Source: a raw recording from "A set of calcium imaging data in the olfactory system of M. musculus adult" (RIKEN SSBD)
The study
In vivo two-photon GCaMP imaging at several levels of the adult mouse olfactory system (sensory neuron cell bodies, their axon terminals in glomeruli, mitral/tufted cells), comparing activity during nasal airflow and during odors at several dilutions.

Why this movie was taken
It is one recording of many in that collection, not chosen for what it shows, and may be uneventful. A living, tracheotomized mouse expresses the calcium indicator GCaMP3 in olfactory bulb mitral/tufted cells (dendrites in glomeruli, inferred). Odor: guaiacol 1:1000 (inferred from the file label), for 12 s. Artificial sniffing, one cycle per 0.6 s (inferred). Stimulus times were not recorded; odor onset near 55 s is inferred from sampled trials of this series. Both panels show the same 425 x 24 µm strip, 0.66 µm per pixel (enlarged 3x). Top: fluorescence, gray, lightly smoothed. Bottom: dF/F against the 48-53 s mean, 4 µm blur: black no change, red +30%, yellow +80%, white +150% or more, blue -25%, cyan -50%. 277 frames, 0.101 s apart, each the mean of 3 scans, cover 48.0-75.8 s of an 81 s recording. Detector offset was not subtracted; motion and bleaching are uncorrected. No structure is labelled.

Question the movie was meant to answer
Does fluorescence in this strip change around the odor exposure or with the sniff cycle, and if so where, when and in which direction?

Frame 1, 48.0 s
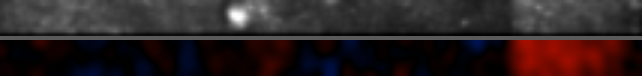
This strip crosses the glomerular layer of the olfactory bulb, where axons of sensory neurons sharing one odorant receptor converge on a glomerulus and release glutamate onto mitral and tufted cell dendrites. Those dendrites fill with calcium when excited, and GCaMP3 brightens; periglomerular and short-axon cells restrain them by inhibition. In other work, nasal airflow alone drives sensory axons in about half of all glomeruli, to an extent that seems to depend on the receptor [PMC13116878]. Since the mouse breathes through its trachea, artificial sniffing sets nasal airflow independently of breathing. Guaiacol, expected near 55 s, will test which glomeruli it excites or suppresses on top of that rhythm.

Before odor, one territory is already active. A sharply bounded patch about 75 µm wide, the size of a mouse glomerulus, sits about 15-20% above its own 48-53 s mean, while neighbouring neuropil stays near baseline with only faint, scattered deviations. Its dendrites are probably caught near the peak of a sniff-driven or spontaneous calcium fluctuation; a single frame cannot tell which. Confinement to one patch argues against bleaching or whole-field motion. The brightest object, about 14 µm across, is probably a labelled cell body, perhaps an external tufted cell; its high fluorescence without comparable change suggests strong expression or steady calcium rather than a current response.

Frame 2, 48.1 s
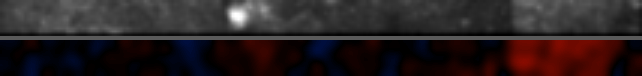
The active glomerulus's mitral/tufted dendrites stay above baseline but may be starting to lose calcium. The excess slips from about +16% to +12% across much of the patch, while the patch keeps its sharp edge against quiet neuropil. If this is a real decline, the dendrites are probably past the peak of an excitatory drive, with pumps and exchangers clearing calcium and GCaMP3 releasing it over a few hundred milliseconds. That would suit either a sniff-locked transient or a spontaneous burst. A single 0.1 s step cannot show whether the fall continues, so it needs the next frames to confirm it.

Elsewhere, the faint positive and negative patches rearrange without forming a glomerulus-sized response, and the bright presumed cell body holds steady. Nothing suggests a strip-wide change.

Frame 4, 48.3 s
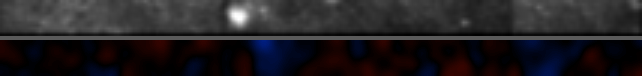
The active glomerulus's mitral/tufted dendrites have lost their excess calcium, confirming the decline suspected at 48.1 s. Their GCaMP3 signal falls across the whole patch in two successive steps, reaching roughly its 48-53 s mean and slightly below it in places within about 0.2 s. A common loss of excitatory drive probably lets pumps and exchangers clear calcium throughout the tuft, perhaps hastened by periglomerular inhibition. Because that mean averages over active and quiet moments, dipping below it need not mean active suppression.

A fall this quick fits the off-phase of a 0.6 s sniff cycle better than a long spontaneous burst, but only a repeated rise at that interval would establish sniff locking. The patch remains brighter than its neighbour in raw fluorescence, consistent with more labelled dendrite or higher resting calcium.

Neuropil beside the bright presumed cell body also falls, from about 5% above its mean to 6% below. That is more than frame noise, though slight motion of the bright cell could still contribute.

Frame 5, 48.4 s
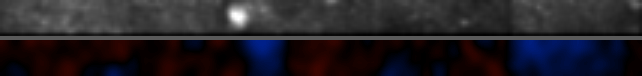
The active glomerulus's mitral/tufted dendrites are still losing calcium, and the whole patch is now about 5-10% below its 48-53 s mean, where only parts were below it a frame ago. The edge against quiet neuropil is as sharp as during the excess, so the same tuft is probably swinging from peak to trough as its shared input lapses. If sniffing drives this, calcium should rise again by about 48.6 s. Inhibition could deepen the trough, but passive clearance is enough to explain it.

The neuropil beside the bright presumed cell body also stays below its mean, by about 8%, now as a compact patch about 25 µm wide spanning the strip. Its persistence and compact outline make a real decline likely. It may be a second tuft, or part of one, falling in step with the first. The steady cell body argues against a large movement, though slight motion remains possible. Elsewhere, only faint fluctuations appear.

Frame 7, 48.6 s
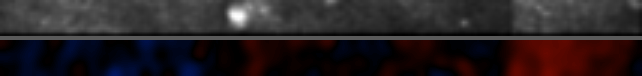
The active glomerulus's mitral/tufted dendrites are refilling with calcium, on the schedule a 0.6 s sniff cycle predicts. Their GCaMP3 signal climbs from the trough to about its 48-53 s mean, then to roughly 10-15% above it, across the whole patch in about 0.2 s. Having also been in excess at 48.0 s, the tuft has now gone through one full swing in about 0.6 s. This favours sniff locking over an isolated burst, though one repeat is not proof. Probably each nasal airflow pulse makes the converging sensory axons release glutamate together, so voltage-gated and NMDA-receptor calcium entry outpaces clearance throughout the tuft. Odor is not yet expected, so airflow or trace odor is the likelier drive.

The small patch beside the bright presumed cell body also recovers, from below its mean to slightly above, supporting a weaker second tuft in phase, though slight motion remains possible. Neuropil farther away shows only faint, patchy negative deviations.

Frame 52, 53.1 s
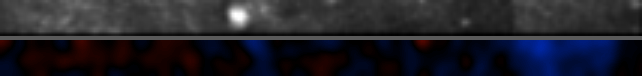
The sniff-linked calcium rhythm has persisted for several seconds before odor, with no clear build-up or fading, so the trough at 53.1 s is a momentary phase rather than new suppression. The active glomerulus's tuft goes from trough (about -9% at 52.5-52.6 s) to peak (+10% at 52.8 s) and back in about 0.6 s, and a peak recurs at almost every 0.6 s step from 48.6 to 52.8 s. This strengthens the case for sniff locking. Calcium jumps above its mean within about 0.1 s but takes about 0.3 s to fall from peak to trough, as expected if synchronous sensory glutamate drives entry and slower clearance and GCaMP3 unbinding follow.

The small patch beside the presumed cell body cycles in phase, peaking near +12% and swinging as widely as the larger tuft, so it is not clearly weaker, as I had suggested. A second tuft is now more likely, because no sideways tissue movement accompanies the rhythm. Neuropil on the cell body's other side hints at the opposite phase, but by less than 1% and with a similar trace in the silent neuropil, so slight tissue pulsation explains it as well as inhibition does.

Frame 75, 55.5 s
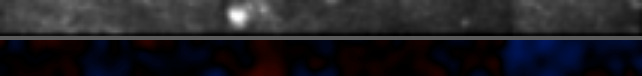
The small tuft beside the presumed cell body has just had its strongest calcium transient so far, possibly its first response to guaiacol. Its GCaMP3 signal goes from about 5% below its mean at 55.1 s to about +18% at 55.3 s, against +9-13% in the preceding sniffs, then returns almost to its mean by 55.5 s. The larger glomerulus rises at the same time but reaches only about +6%, no more than in earlier sniffs, and is below its mean again by 55.5 s. The growth is therefore local.

The rise at 55.2 s comes four sniff cycles after the rise before the 52.8 s peak, so the rhythm has kept its timing. Odor-activated sensory axons probably release extra glutamate onto this tuft during the airflow pulse, and clearance then removes the calcium. With odor onset only inferred, one enlarged cycle and no gain in any other territory, a chance strong sniff response remains equally possible. The steady cell body argues against motion. The opposite-phase hint on its other side does not clearly recur.

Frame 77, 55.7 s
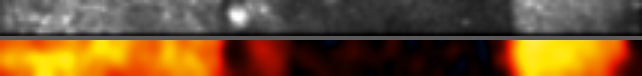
Guaiacol has probably reached the olfactory epithelium, strongly exciting two separate glomerular territories. In the sniff-active glomerulus, tuft GCaMP3 climbs from about 4% below its mean to roughly +30%, then +75%, in 0.2 s, far above any pre-odor swing. A broad territory on the far side of the presumed cell body, almost silent until now, rises in step to about +20%, then +60%. At nearly 150 µm and running out of view, it may contain more than one glomerulus; its uneven hot spots probably reflect dendrite-rich regions.

Odor-bound receptors probably drive sensory axons hard enough to recruit tufts that airflow alone did not. The rise starts at 55.6 s, one to two frames before the next airflow-driven rise was due, as expected if strong odor drive brings sensory axons to threshold earlier in the sniff, and it has not visibly peaked. Intervening neuropil stays near baseline and the cell body barely changes, which argues against motion.

The small tuft has only reached about +20%, similar to its transient at 55.3 s, and is still rising. Because the two strongly driven territories did not grow at 55.3 s, that earlier transient need not have been an odor response.

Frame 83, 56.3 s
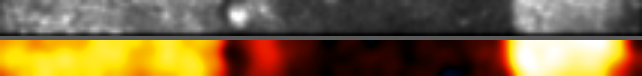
Guaiacol now drives the three territories with different dynamics. In the sniff-active glomerulus, tuft calcium climbs from about +75% to nearly +140% by 56.1 s and eases only to about +134% by 56.3 s. Excitation probably outlasts each airflow pulse, or new calcium arrives before the last is cleared. GCaMP3 saturation could also flatten the response. The change display clips in the tuft's centre around the peak, but the unclipped fluorescence shows no sniff rhythm hidden there.

The broad territory beyond the presumed cell body follows the sniffs instead: it peaks near +75% at 55.8 s, falls to about +42% by 56.1-56.2 s, then returns to about +80% in one step at 56.3 s. Rises 0.6-0.7 s apart suggest repeated, synchronous sensory input, with clearance incomplete between pulses.

The small tuft lags slightly, peaking near +42% at 55.9 s, falling to about +16%, and starting up again. It therefore responds well beyond its pre-odor range. Intervening neuropil stays within a few percent of baseline, so recruitment remains glomerulus-specific.

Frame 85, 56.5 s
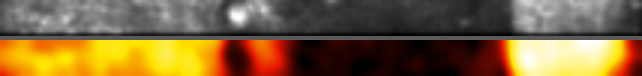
The tufts are passing through a second odor-driven sniff pulse, and the small tuft again runs late. In the broad territory, GCaMP3 holds near +80-85% at 56.3-56.4 s and then eases to roughly +73% by 56.5 s, most clearly toward its out-of-view end. The small tuft is still gaining calcium, from about +27% to +38%, close to its first odor peak 0.6 s earlier. A lag of about 0.1 s on both cycles makes a real latency difference likelier than noise. Its sensory axons may be less sensitive to guaiacol and need longer to fire, or periglomerular inhibition may delay its tuft; calcium cannot separate these. In other work with artificial inhalation, mitral and tufted cells show a range of response latencies wider than their sensory input explains [PMC6597857].

The sniff-active glomerulus remains near +130%, slipping slightly by 56.5 s, so its sustained high calcium continues. The presumed cell body between two active tufts rises only 7-9%. It may belong to neither, or its indicator may be nearly saturated, though on so bright a cell a small percentage is still a sizeable signal and could include scattered light from its neighbours.

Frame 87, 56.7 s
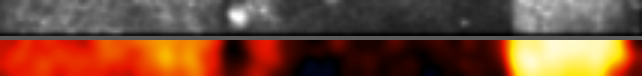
The broad territory and the small tuft are now clearing calcium between sniffs, while the sniff-active glomerulus loses it only slowly. In the broad territory, GCaMP3 drops from about +73% to about +34% toward the out-of-view end, and to about +53% near the presumed cell body. This is as low as the previous trough, so calcium is not building up from sniff to sniff here. The better-retained end could be a separate glomerulus or simply a more strongly driven part of the same one. The small tuft also falls, from about +38% to +24%.

The sniff-active tuft slides from about +129% to +120%, below the display limit, so clipping does not hide a larger fall. Before odor it emptied within about 0.3 s, so slow GCaMP3 kinetics alone do not explain so shallow a decline. Sensory input outlasting the airflow pulse, or near-saturated indicator, probably sustains it. Negative spots in the intervening neuropil remain near flicker and do not establish inhibition.

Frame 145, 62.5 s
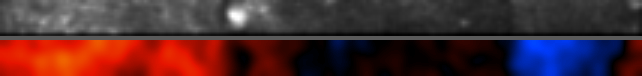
The sniff-active glomerulus has gone from the strongest response to suppression, probably while guaiacol is still flowing. Its tuft GCaMP3 collapses from about +120% through +50% near 57.7 s and crosses its mean near 58.8 s, then settles 15-20% below it from about 60 s, under the pre-odor troughs of about -10%. The rhythm almost stops too, shrinking to about a tenth of its pre-odor size. Its sensory neurons may have adapted, or overly strong drive may have inactivated their sodium channels, as proposed for sensory neurons at high odor concentration [PMC6045664]; GABA or dopamine acting on their terminals, or inhibition of the tuft itself, could contribute. Tissue just beyond its border stays slightly above baseline, which argues against bleaching or motion.

The broad territory follows every sniff throughout, with peaks falling from about +80% to a steady +47%. In this sniff it rises from about +14% at 62.1 s to +47% at 62.3 s, then declines more slowly. This suggests partial adaptation, reaching a plateau. The part near the presumed cell body is no longer the strongest, so subregions, perhaps separate glomeruli, adapt differently. The small tuft's peaks have also fallen, from about +39% to +13%.

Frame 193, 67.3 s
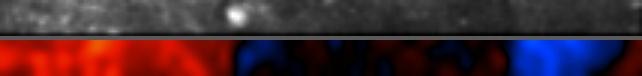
Up to about 67.3 s, probably near the end of the nominal 12 s of guaiacol, the broad territory keeps responding to each sniff, the sniff-active glomerulus stays suppressed, and the small tuft has lost its extra excitation. The broad territory's tuft GCaMP3 drops to about +10% at 66.9 s, jumps to about +46% by 67.1 s, then declines. Its peaks have stayed at +44-48% since 62.3 s, with troughs only slightly lower, so the adaptation I suggested has levelled off. Sensory axons here probably recover between airflow pulses, with clearance emptying the dendrites a little more fully.

The sniff-active glomerulus stays 15-20% below its mean through the whole cycle, with at most a 1% ripple, so its suppression is lasting. The small tuft still cycles, now between about -8% and +3%, and its peaks have slipped from +13% at 65.3 s. Its troughs match those before odor, so this is a return to its airflow range rather than clear suppression. A response that fades after such modest excitation suits adaptation or inhibition better than depolarization block.

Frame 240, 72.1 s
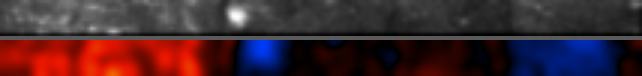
Guaiacol has probably ended, and the three territories react differently. The broad territory's sniff peaks step down from about +46% at 67.1 s to +37% at 67.7 s and +27% at 68.3 s, some 12 s after the first response, matching the nominal exposure. They then hold near +28-31%, with troughs near +7%, although this tuft was almost silent before odor. Lingering guaiacol in the nasal mucus or airflow line could keep its sensory axons firing.

The suppressed glomerulus is regaining a sniff rhythm, beginning with faint rises near 70.7 s. Its tuft GCaMP3 falls to about -18% at 71.7 s but returns to -7% at 71.9 s, more fully in the half facing the intervening neuropil (about -3%) than in the other (about -10%). This argues against lasting damage or bleaching, and fits sensory axons recovering from adaptation or block, or inhibition lifting, unevenly across the tuft.

The small tuft moves the opposite way. After a last clear peak of +14% at 67.7 s it sinks to about -15% by 71 s and nearly loses its rhythm. Delayed inhibition or slow adaptation could explain it; a sideways drift of less than 1 µm is too small, but a focal shift cannot be excluded.

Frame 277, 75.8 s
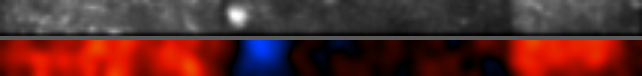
The sniff-active glomerulus has passed from recovery to strong, sniff-locked excitation, overshooting its pre-odor activity. Its tuft's peaks grow with every sniff, from about +1% at 72.5 s through +13%, +28%, +39% and +49% to +57% at 75.5 s, with no sign of levelling; before odor it cycled within about 10% of its mean. In the last sniff it rises from about +12% and falls back to +28%. Nearly the whole tuft now participates, so the earlier unevenness was transitional.

Probably, falling guaiacol lets its sensitive sensory axons leave adaptation or depolarization block while leftover odor still excites them. The new rhythm also comes about 0.13 s earlier in the sniff than the pre-odor rhythm did, close to the timing of the odor-driven broad territory, which suits leftover odor better than restored airflow drive alone. Rebound after inhibition lifts is an alternative.

The broad territory swings from about +12% to +45% in the last sniff, and its peaks have grown from about +30% at 72.0 s, so the two territories strengthen together. They are now almost synchronous, the recovered tuft leading by less than a frame.

The small tuft stays near -15% with only a trace of rhythm. Recovery is therefore glomerulus-specific, although slow focal drift there cannot be excluded.

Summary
In the olfactory bulb, sensory axons sharing one receptor excite mitral/tufted dendrites in a glomerulus, and GCaMP3 reports the resulting calcium. Before odor, one glomerulus filled and emptied about every 0.6 s (within about 10% of its mean), probably driven by nasal airflow, and a small tuft beside the presumed cell body cycled with it. From about 55.6 s, probably on guaiacol's arrival, the sniff-active glomerulus rose to nearly +140% by 56.1 s, then collapsed within about 3 s, crossing baseline near 58.8 s. It stayed 15-20% below baseline, with its rhythm almost abolished, until about 70.5 s. Its sniff responses then grew cycle by cycle to +57% at 75.5 s, still rising. A broad, previously silent territory followed individual sniffs throughout: its peaks fell from about +85% to a plateau near +46%, stepped down to +28% at 67.7-68.3 s, and grew again to +45%. The small tuft reached about +42%, returned to its pre-odor range by 67 s, and then sank to about -15%.

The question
Yes, fluorescence changes with both odor and sniffing, but stimulus and sniff times were not recorded. The sniff-active glomerulus cycles before odor (48.0-55.5 s), brightens strongly (55.6-58.7 s), is suppressed (about 59-72 s) and rebounds (from about 72.5 s). The broad territory is silent before odor, then rises with a 0.6 s period after 55.6 s. The small tuft rises, and falls clearly below baseline only from about 68.5 s. Intervening neuropil stays within about 6% of baseline and does not decline, which argues against bleaching. Attribution to guaiacol is strong: three other guaiacol trials of the same field show the same onset, suppression and rebound in the glomerulus (one with a milder undershoot), a step down in the broad territory about 12 s after onset, and a late fall in the small tuft. The percentages are approximate because the detector offset was not subtracted. An odor-free trial would still be needed to separate odor from airflow after 67.6 s.

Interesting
1. The most strongly excited glomerulus became the suppressed one, then overshot, and it did so in all four trials. Its high-affinity sensory axons may enter depolarization block or adapt, though inhibition could do the same. Other work supports both peripheral adaptation after long odor [PMC4585128] and adaptation within the bulb [PMC8474650], and finds that the most sensitive mitral/tufted glomeruli more often lose response at high concentration [PMC11908152]. The sequence is clear, its cause is not. Imaging sensory terminals alongside tufts across dilutions, with and without GABA and dopamine receptor blockers, would separate these.

2. The broad territory's sniff responses dropped by about 40% over two sniffs near 67.6 s, the likely end of the odor, then grew again for 8 s. Simple washout predicts steady decline, so lingering odor alone is incomplete; falling odor with recovery from adaptation, or a lasting gain change, could contribute. The glomerulus's rhythm returned about 0.13 s earlier in the sniff than before odor, which suggests that leftover odor, and not just airflow, drives it. The regrowth and earlier timing recur in the other trials; their cause is held with moderate confidence. Longer recordings with a photoionization detector and pauses in sniffing would test this.

3. The small tuft peaked about 0.1 s late early in the odor, then sank after the odor ended and had not recovered by 75.8 s. The measured sideways drift (under 1 µm) is too small to explain it and the sinking recurs in every trial, so delayed lateral inhibition or adaptation is plausible, but a repeated focal shift is not excluded; confidence is moderate. Motion-corrected repeats, a calcium-insensitive marker and silencing of short-axon cells would help.

